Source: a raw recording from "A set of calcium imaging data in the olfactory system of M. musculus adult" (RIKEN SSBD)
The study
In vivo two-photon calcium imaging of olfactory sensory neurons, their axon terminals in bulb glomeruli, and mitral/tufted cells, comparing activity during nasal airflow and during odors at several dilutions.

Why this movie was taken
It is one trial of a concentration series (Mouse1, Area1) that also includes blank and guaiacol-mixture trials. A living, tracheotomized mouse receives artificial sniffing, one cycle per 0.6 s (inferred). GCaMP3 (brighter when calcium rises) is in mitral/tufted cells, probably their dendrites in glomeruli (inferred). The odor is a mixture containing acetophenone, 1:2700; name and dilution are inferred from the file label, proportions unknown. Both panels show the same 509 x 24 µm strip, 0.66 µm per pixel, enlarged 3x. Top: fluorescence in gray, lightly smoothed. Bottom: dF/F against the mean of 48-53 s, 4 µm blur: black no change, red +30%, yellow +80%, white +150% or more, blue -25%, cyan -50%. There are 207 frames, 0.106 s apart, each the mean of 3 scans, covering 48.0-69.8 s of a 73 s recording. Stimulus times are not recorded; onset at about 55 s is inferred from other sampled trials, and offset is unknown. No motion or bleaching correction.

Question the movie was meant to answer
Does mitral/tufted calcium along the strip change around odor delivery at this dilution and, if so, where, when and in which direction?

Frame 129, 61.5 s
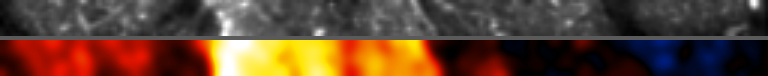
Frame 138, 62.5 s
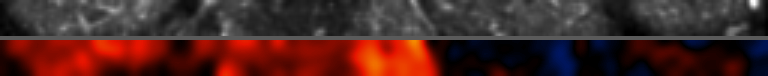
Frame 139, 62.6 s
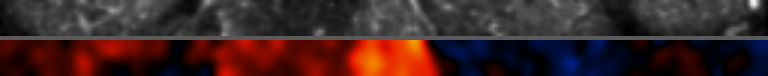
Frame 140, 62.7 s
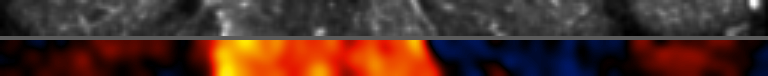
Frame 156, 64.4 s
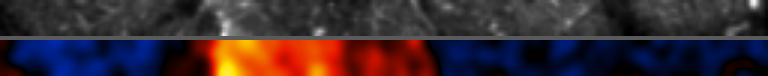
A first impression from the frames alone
Strong glomerulus skips one sniff near the inferred odor offset, then resumes sniff-locked firing for at least 7 s. Seen: after the 61.5 s refill calcium falls to about +10-20% at 62.5-62.6 s, with no crest near 62.2 s, then jumps within one frame at 62.7 s and crests about every 0.6 s until the end. The pause spans about two cycles, so the sniff phase is kept and not reset. The right territory crests at 62.2 s, so airflow drive continued. Lingering odor alone predicts a monotonic decline, not a gap and a restart. Inference: a brief clean-air flush followed by odor desorbing from mucosa or tubing, a transient offset inhibition, or sensory after-activity gated by airflow.

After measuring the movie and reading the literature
Smell glomerulus skips one sniff after odor ends
In three of three weak-odor trials from one mouse, a very sensitive odor-processing unit in the brain missed a single sniff just after the odor apparently ended, then responded to each sniff again until the clip stopped about seven seconds later.

Seen: in 3 of 3 low-dose odor trials the strong glomerulus misses one sniff at about the time odor ends, and then resumes. In the 1:2700 acetophenone-mixture trial it crests at 61.65 s, falls without interruption to 62.60 s, more than triples in dF/F within one frame, and stays sniff-locked until the clip ends. After 55 s one of 22 rise intervals is double, 1.27 s. The reader's 'two cycles' is crest to crest; one sniff is lost. The sniff grid is kept. The guaiacol mixture at 1:2700 and acetophenone mixture at 1:8100 each have one double rise interval, also at switch-off, and the gap survives every crest threshold. Restart is abrupt at 1:2700 and gradual at 1:8100. At 1:100 the test is impossible because the glomerulus has collapsed, and it regains its rhythm only at 66-69 s.

Data handling is an unlikely cause: no repeated frames, shifts below 0.4 px, six of six sub-bands stopping together, and 0.1 s averaging that cannot create a 0.6 s gap. The excerpt ends at 69.8 s, so the full length of after-activity is unknown.

Evidence against a simple story should be stated. Airflow continuity is well supported in two trials, but in the guaiacol trial only one of four other regions shows a crest in the window. The blank has a small crest there, with two weak sniffs in a row; weak sniffs also occur in 5 of 33 other blank sniffs.

A left glomerulus bursts at 55.20 and 61.23 s in the blank, probably at valve switching (inference), and the missed sniff follows this mark in 3 of 3 low-dose trials. An equal onset burst in the blank does not suppress the strong glomerulus.

The cause is untested. The first reader held that lingering odor predicts only a smooth decline. With adaptation that is not so: 50 of 943 toy runs give a gap and restart from odor that only falls. However, only 6 of 50 reproduce the dose effect and none the decline during odor. I therefore put adaptation plus residual odor at about 0.4, a clean-air flush at 0.3 and active offset inhibition at 0.2. Odor detection at the nostril and sensory-terminal imaging would separate them.

The nearest paper that I opened, PMC13066794, shows post-odor glomerular activity lasting seconds. What remains as new is the one-sniff gap with sniff-locked restart in an active glomerulus, in one mouse and one area, one trial per condition. I found no report of it in limited searches; the source paper could not be read and may plot it.

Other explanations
1. Brief clean-air flush at switching, odor then returning from tubing or mucosa: 0.3. For: abrupt and valve-locked in 3 of 3; in Guamix2700 r1 and far right stop at once; the blank also has two weak sniffs then. Against: the central region rises from 62% to 98% during that sniff in Guamix2700 and also rises in Acpmix2700; slower restart at 1:8100 needs an added assumption. Not excluded.
2. Brief active offset inhibition in the bulb, then after-discharge: 0.2. For: offset responses in far right and central regions; weak blank sniffs follow the left burst at offset. Against inhibition by that burst: at blank onset an equal burst leaves rises of 28 and 22. One against one; not excluded.
3. Release from desensitization or depolarization block with sensory after-discharge gated by airflow: 0.07. Collapse at 1:100 fits; at low dose firing is sniff-locked before offset.
4. Lost sniff or airflow failure: 0.02. Other regions crest in the window in 2 of 4 (Acpmix2700), 1 of 4 (Guamix2700, left only) and 3 of 4 (Acpmix8100). Evidence is weakest in Guamix2700.
5. Motion, splice, averaging or display: 0.01. Each frame averages 3 scans (0.106 s), too short to make or hide a 0.6 s cycle.

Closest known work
Nearest opened: PMC13066794 (passages read). Mitral/tufted glomerular imaging in mice: odor-specific OFF responses persist for seconds, mainly in different glomeruli from ON responses, and are attributed to release from inhibition. Same: long post-odor glomerular activity. Left as new: a one-sniff gap, then sniff-locked restart, in a glomerulus that was ON.
PMC8059884 (passages read): glutamate input to mitral/tufted cells shows prolonged increases returning slowly after offset in some glomeruli, and suppression is mostly matched by input. Same: an input-side cause is plausible. Differs: no gap in the passages read.
PMC3610170 (passages read): apparent offset responses can come from sniff bursts; here sniffing is regular.
PMC9352350 (passages read): sensory-input maps; adaptation before offset mentioned once.
PMC4585128 (title and abstract opening only): output decline after prolonged odor reflects reduced peripheral input.
Matsumoto 2009 and Patterson 2013 (persistent discharge, odor afterimage) seen only as references; Patterson, PMC3761593, could not be opened.

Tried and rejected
Motion, duplicate frames, one bright process. Threshold choice: offset gap present at all five crest thresholds in 3 of 3 trials. Per-sniff rises in a check used windows misaligned with the strong glomerulus and were replaced by a check. A first model check counted the last odor sniff as the first post-odor sniff by an indexing error and was discarded; a check corrects it and reproduces 50 of 943. Exponential fit to the gap has asymptotes below baseline, so no decay constant is used. Guamix8100 is not available.

